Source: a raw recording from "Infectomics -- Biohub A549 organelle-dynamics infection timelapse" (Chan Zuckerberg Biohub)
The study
Live A549 human lung adenocarcinoma cells carrying a fluorescent organelle reporter and a viral-infection biosensor are imaged in 3D over time by label-free and light-sheet fluorescence microscopy (Mantis), uninfected or infected with a flavivirus.

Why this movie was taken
It is one of nine fields of the Zika virus well (MOI 5); nine fields of an uninfected well (A1) are the control. The collection records organelles and cell state during infection; this field was not chosen for what it shows. Top panel: fluorescence, green = SEC61B (endoplasmic reticulum), magenta = mCherry infection sensor. From general knowledge, not the record, such sensors are anchored in the endoplasmic reticulum and move into the nucleus once the viral protease cuts them. Bottom panel: label-free phase of the same field, one plane. 55 frames, 30 min apart, 3 to 30 h after infection (taking the archive's 'hours post perturbation' as the first frame); virus was added before filming. 0.186 µm per pixel. Fluorescence is a projection that may not span the whole cell depth, at gamma 0.7 and fixed contrast; bright parts can saturate. Bleaching, drift and focus are uncorrected. Fields of one well can overlap.

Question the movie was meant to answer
Do sensor distribution, endoplasmic reticulum signal and cell shape change over this period, when, and in which cells?

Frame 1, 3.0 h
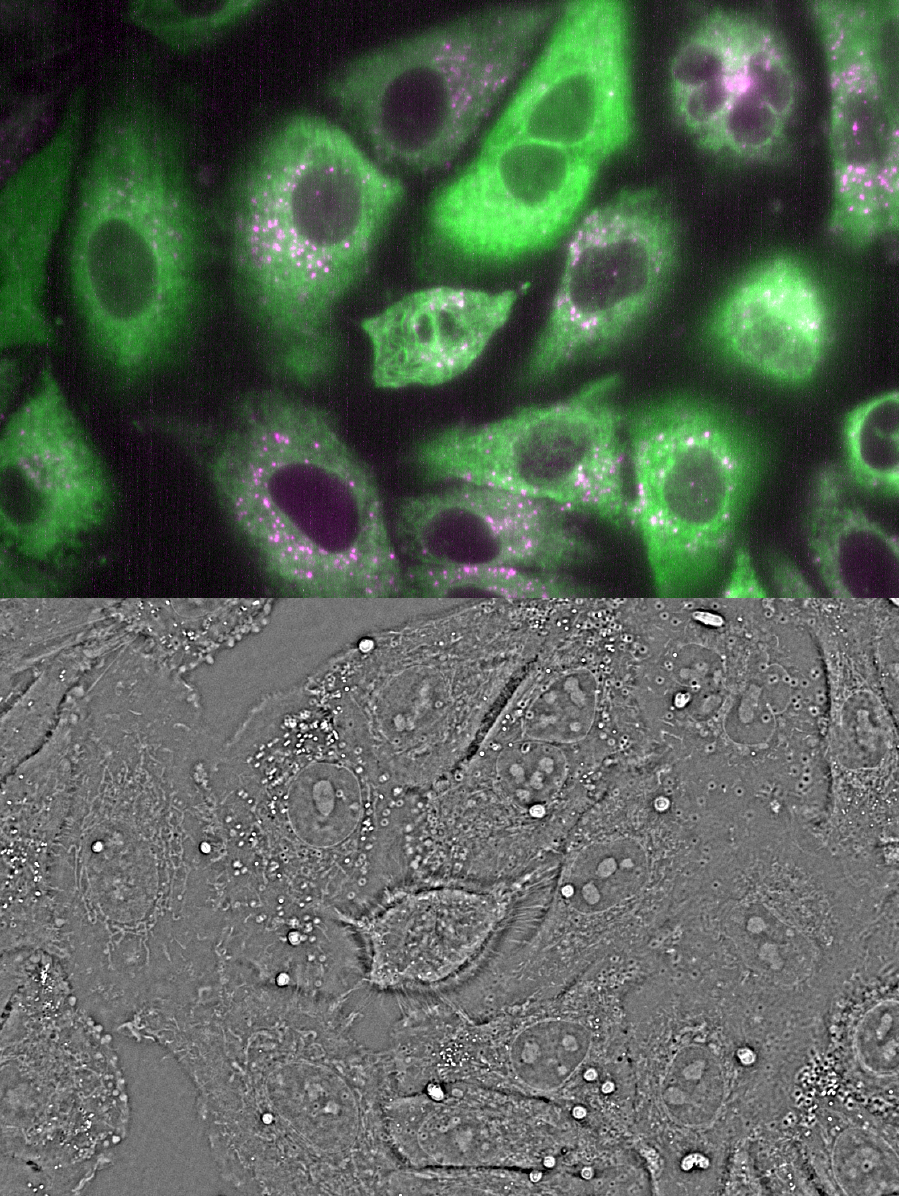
These A549 lung epithelial cells are at an early stage, with intact cytoplasm and no clear sign yet of viral takeover. SEC61B, a subunit of the translocon that threads new proteins into the endoplasmic reticulum, marks a network filling each cell and continuous with the nuclear envelope. Zika virus depends on this organelle: in other work, its RNA is translated there into a polyprotein, cut partly by the viral NS2B-NS3 protease, and copied in remodelled ER membranes. Protease activity should also release the mCherry sensor so that it enters the nucleus, making nuclear mCherry the readout to follow.

At 3 h, mCherry fills the cytoplasm diffusely and rims the nuclei, as an ER-anchored sensor should; bright puncta, often clustered beside the nucleus, stand out but hold only a small share of it, and are probably lysosomes with degraded sensor, or aggregates. Nuclei are dimmer than the cytoplasm around them, about 0.3-0.8 of it, much as in uninfected cells at this time, so their faint haze is baseline. Reporter levels differ widely between cells, so each must be its own reference. Phase shows most cells flat and spread, with distinct nucleoli. One small cell bristles with retraction fibres and holds paired ER-poor bands instead of a nucleus, so it is probably in mitosis. Another has a multilobed nucleus around a central mCherry cluster. Such variation cannot yet be attributed to infection.

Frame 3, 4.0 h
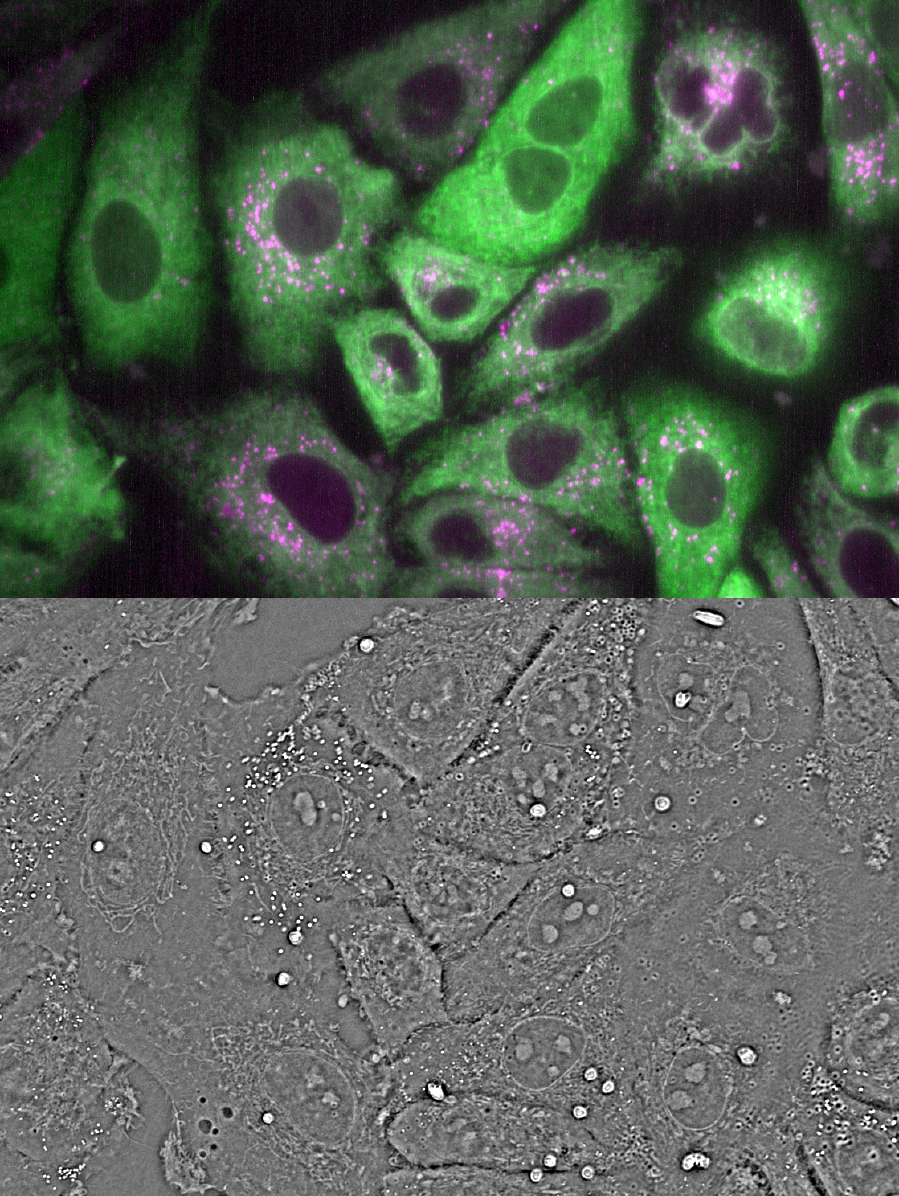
One cell completes division in this hour, so at least this cell still runs its cell cycle this early. The paired SEC61B-poor bands inside the bristling cell at 3.0 h were probably separating chromosomes, which exclude ER, and its retraction fibres would have kept it anchored as it rounded. By 3.5 h it has become two compact daughters, and by 4.0 h both have flattened against their neighbours. SEC61B now outlines each new nucleus, consistent with ER membrane rebuilding the nuclear envelope around the chromatin. One nucleus is still curved around mCherry puncta, probably near the centrosome, and both daughters inherited puncta.

No cell shows a convincing rise in nuclear mCherry, the daughters included. Sharper nuclear borders in several neighbours probably reflect focus. Protease activity is therefore not yet detectable, though this does not show that these cells are uninfected.

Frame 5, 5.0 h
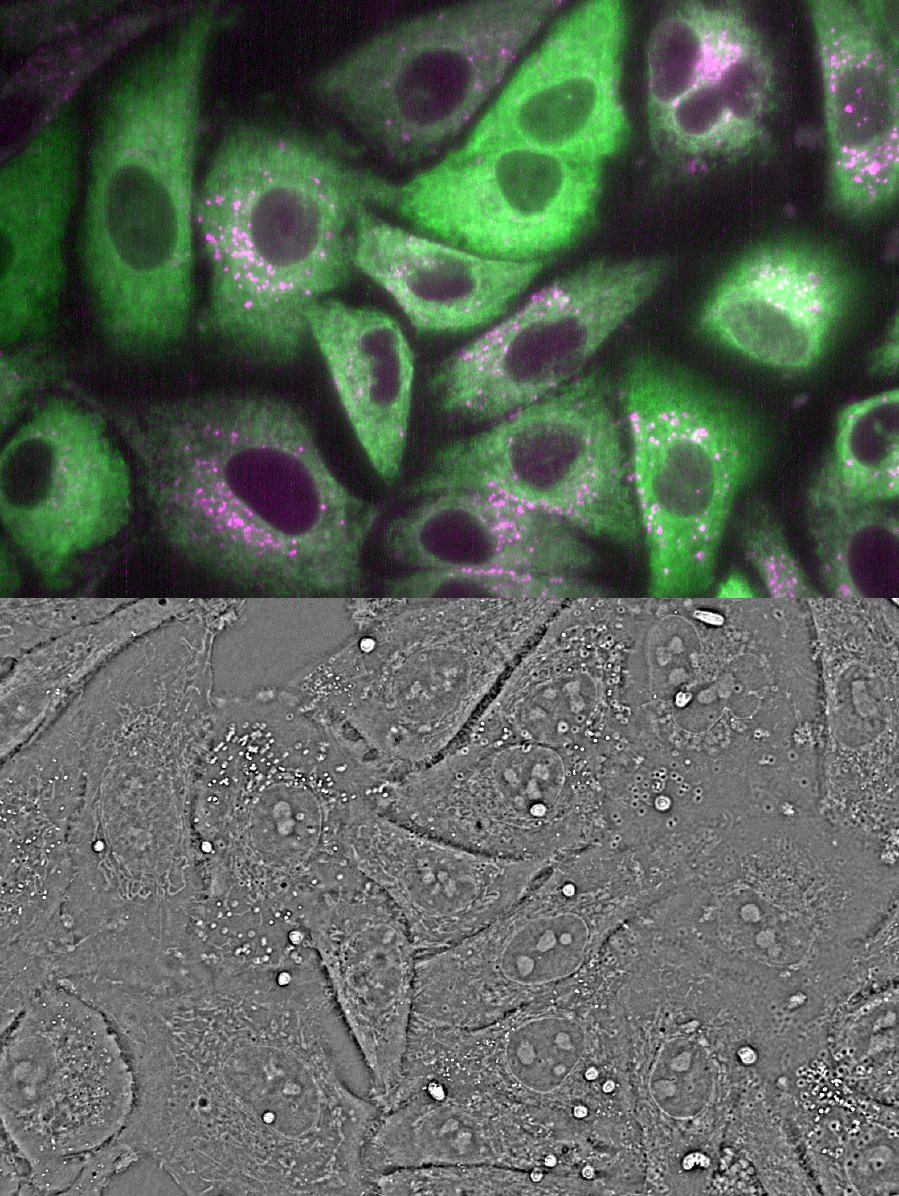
The two daughters are returning to interphase: each spreads from a compact body into a flat, tapered cell that wedges between its neighbours. This probably reflects rebuilding of adhesions and actin-driven protrusion after mitosis. Their SEC61B network fills the new outline, and small nucleoli become discernible in the upper daughter, consistent with ribosomal RNA synthesis restarting. The lower nucleus stays indented. Their clustered mCherry puncta become fainter and more scattered, perhaps as the organelles redistribute away from the centrosome, although a focus change could contribute.

At the left edge, another cell draws its ragged margin into a smooth, thicker oval, and its nucleus becomes clearly visible. It has pulled in its periphery, but nothing shows whether this is pre-mitotic rounding, migration or stress. The multilobed nucleus keeps its lobes around the mCherry cluster, so this is a persistent abnormality rather than a passing mitotic shape.

Nuclear mCherry shows no convincing rise in any cell, and the ER shows no new remodelling, so viral protease activity remains undetected.

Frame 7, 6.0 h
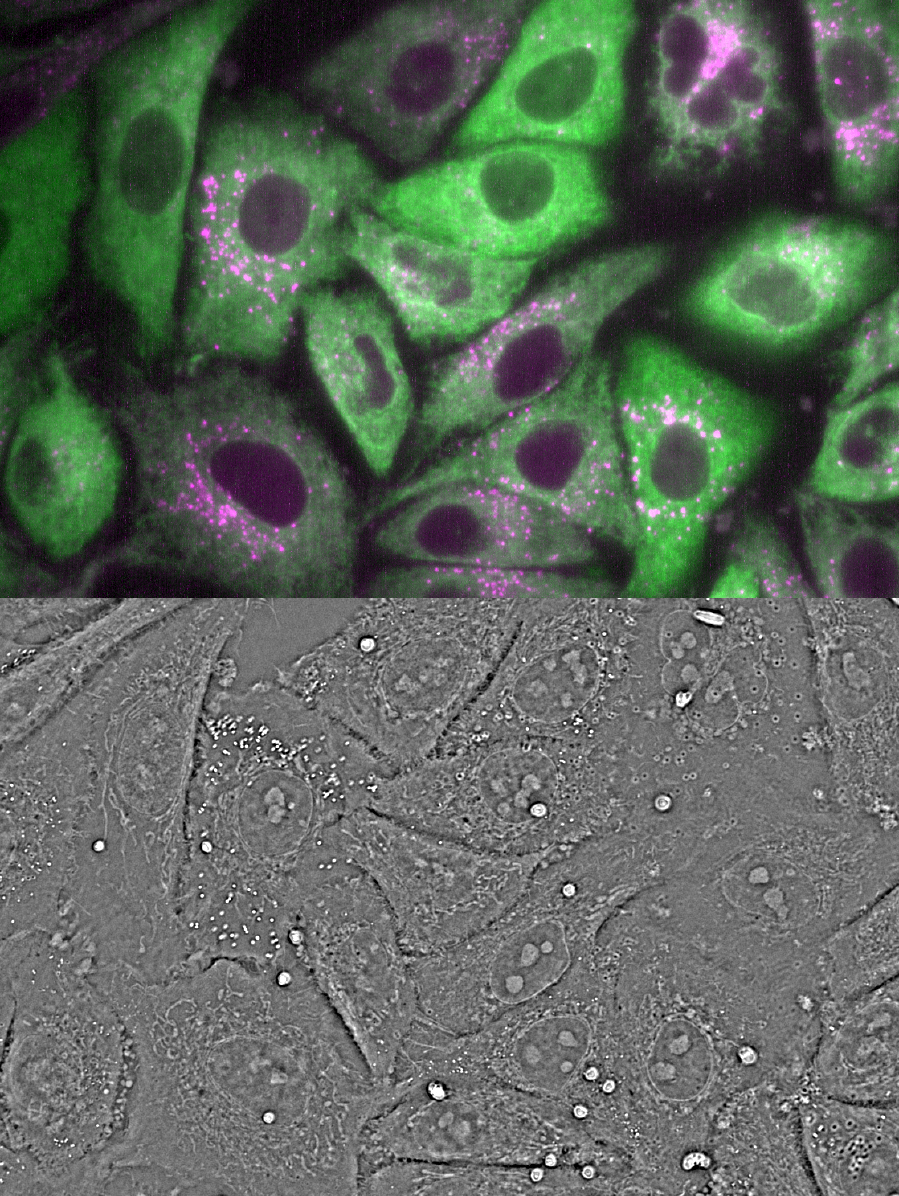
The cells are mainly reshaping and adjusting their contacts, with no sign of viral takeover. The cell right of centre, compact at 5.0 h with its ER heaped beside the nucleus, spreads into a broader diamond by 6.0 h. Its SEC61B network and puncta extend with it, consistent with renewed adhesion and protrusion. The recent daughters keep flattening: the lower loses its sharp wedge shape, while SEC61B signal now crosses the upper one's nucleus, probably from ER above it or a nuclear fold.

The left-edge cell does not enter mitosis. It narrows and extends a pointed process upward, and its nucleus becomes obscured, so motility or a transient contraction now fits better than pre-mitotic rounding.

Around the multilobed nucleus, mCherry puncta gather more densely between the lobes and the peripheral ER looks lacier, although focus may contribute. No nucleus shows a sustained rise in mCherry, so protease activity remains undetected at 6 h.

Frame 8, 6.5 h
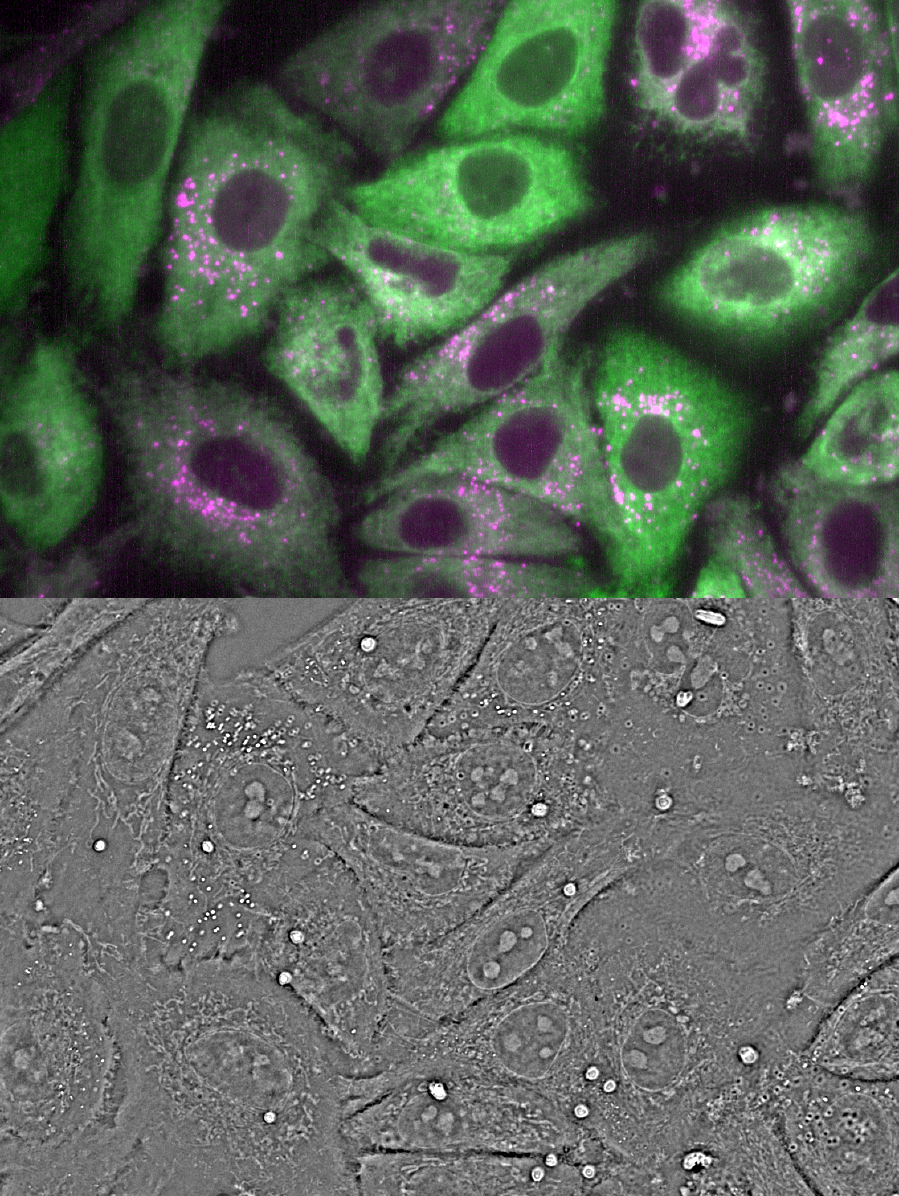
The two daughters are still rearranging their nuclei and surrounding ER after division, while viral takeover remains undetected. In the upper daughter, the SEC61B signal that crossed the nucleus at 6.0 h has cleared, revealing one elongated, gently curved nucleus. This favours overlying ER or a change in nuclear tilt or focus over a lasting split. Dense ER and mCherry puncta now gather in its concave side around a small ER-poor gap, perhaps the centrosome and Golgi region, and the adjacent free margin has become more ragged, suggesting local retraction or ruffling.

The lower daughter shows the opposite change: patchy ER and puncta cover more of its indented nucleus, leaving only a narrow strip clearly exposed. Because the sisters change in opposite directions, a uniform focus shift cannot easily explain both, although local tilt could.

The shared sideways displacement of the cells is stage drift, not migration. Nuclear mCherry shows no clear rise in any cell, so sensor cleavage is still undetected at 6.5 h.

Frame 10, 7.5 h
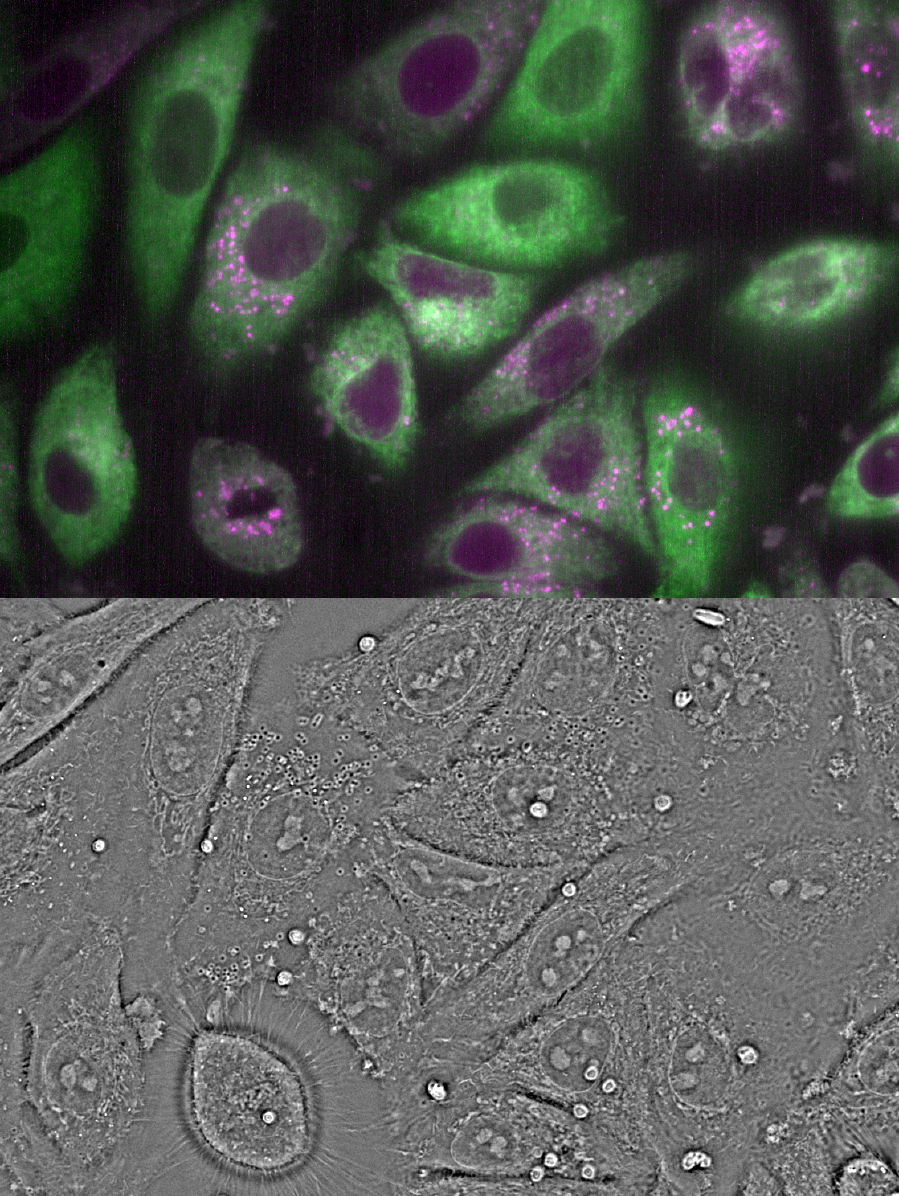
A second cell enters mitosis in this interval, so cell-cycle progression continues at 7.5 h in at least one cell of this infected well. The large, flat cell at lower left is still spread at 7.0 h, when a SEC61B-lined fold crosses its nucleus. By 7.5 h it has rounded up, leaving a halo of radial retraction fibres, and its nuclear outline and nucleoli are gone. A narrow, irregular ER-poor bar now lies at its centre, probably condensed chromosomes nearing metaphase, with mCherry puncta crowded around it, perhaps near the spindle. Such swift rounding fits adhesion loss and cortical tension.

The lower daughter's nucleus reopens into a broad, ER-poor shape, so its narrow strip at 6.5 h reflected overlying ER or tilt. ER gathers densely beside the upper daughter's nucleus. The diamond-shaped cell looks narrower, but phase granules elsewhere invert contrast, so focus may contribute.

Nuclear mCherry may be starting to climb. In the diagonal cell it goes from about 0.5 to 0.7 of the cytoplasmic level between 6.5 and 7.5 h, with a smaller gain in two neighbours, while uninfected nuclei stay near 0.6. This could be the first sensor cleavage, but the change is still small enough for focus to explain.

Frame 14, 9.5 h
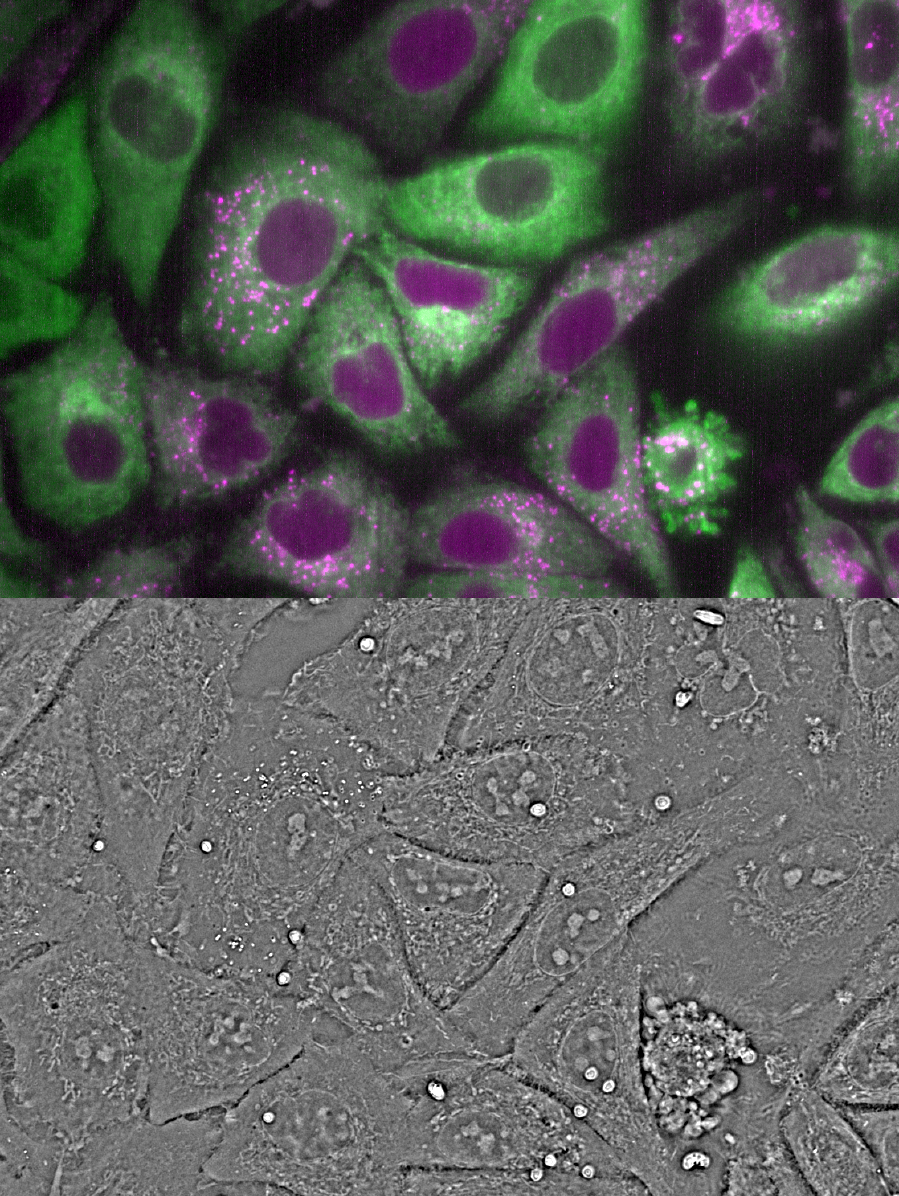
Sensor begins to enter nuclei while division and abrupt death occur side by side. The mitotic cell separates into two daughters by 8.0 h, confirming that its ER-poor bar was condensed chromosomes. The daughters spread, rebuild lobed nuclei and show nuclear mCherry, consistent with import of soluble sensor after the envelope reseals. At the left edge, another cell rounds around an ER-poor plate at 8.0 h and splits by 8.5 h.

Between 9.0 and 9.5 h, the SEC61B-rich, punctate cell between the diamond-shaped cell and a polygonal neighbour collapses into a shrunken, blebbing body with ER in its blebs. This resembles apoptosis, though other deaths can bleb. Its nuclear mCherry stayed flat beforehand, so the cause is unknown.

Nuclear mCherry rises by about half or more since 6.5 h in the diagonal cell, the polygonal neighbour and the cell at the bottom centre, reaching the cytoplasmic level; it is also higher in the first daughters. It rises less in the large punctate cell and is only starting in the ER-bright cell above the diagonal cell. Uninfected nuclei stay near 0.6 of their cytoplasm, so early cleavage by viral protease is the likeliest reading. With a related ER-anchored sensor, dengue-infected cells began to fill their nuclei at about 8 h (PMC9640912).

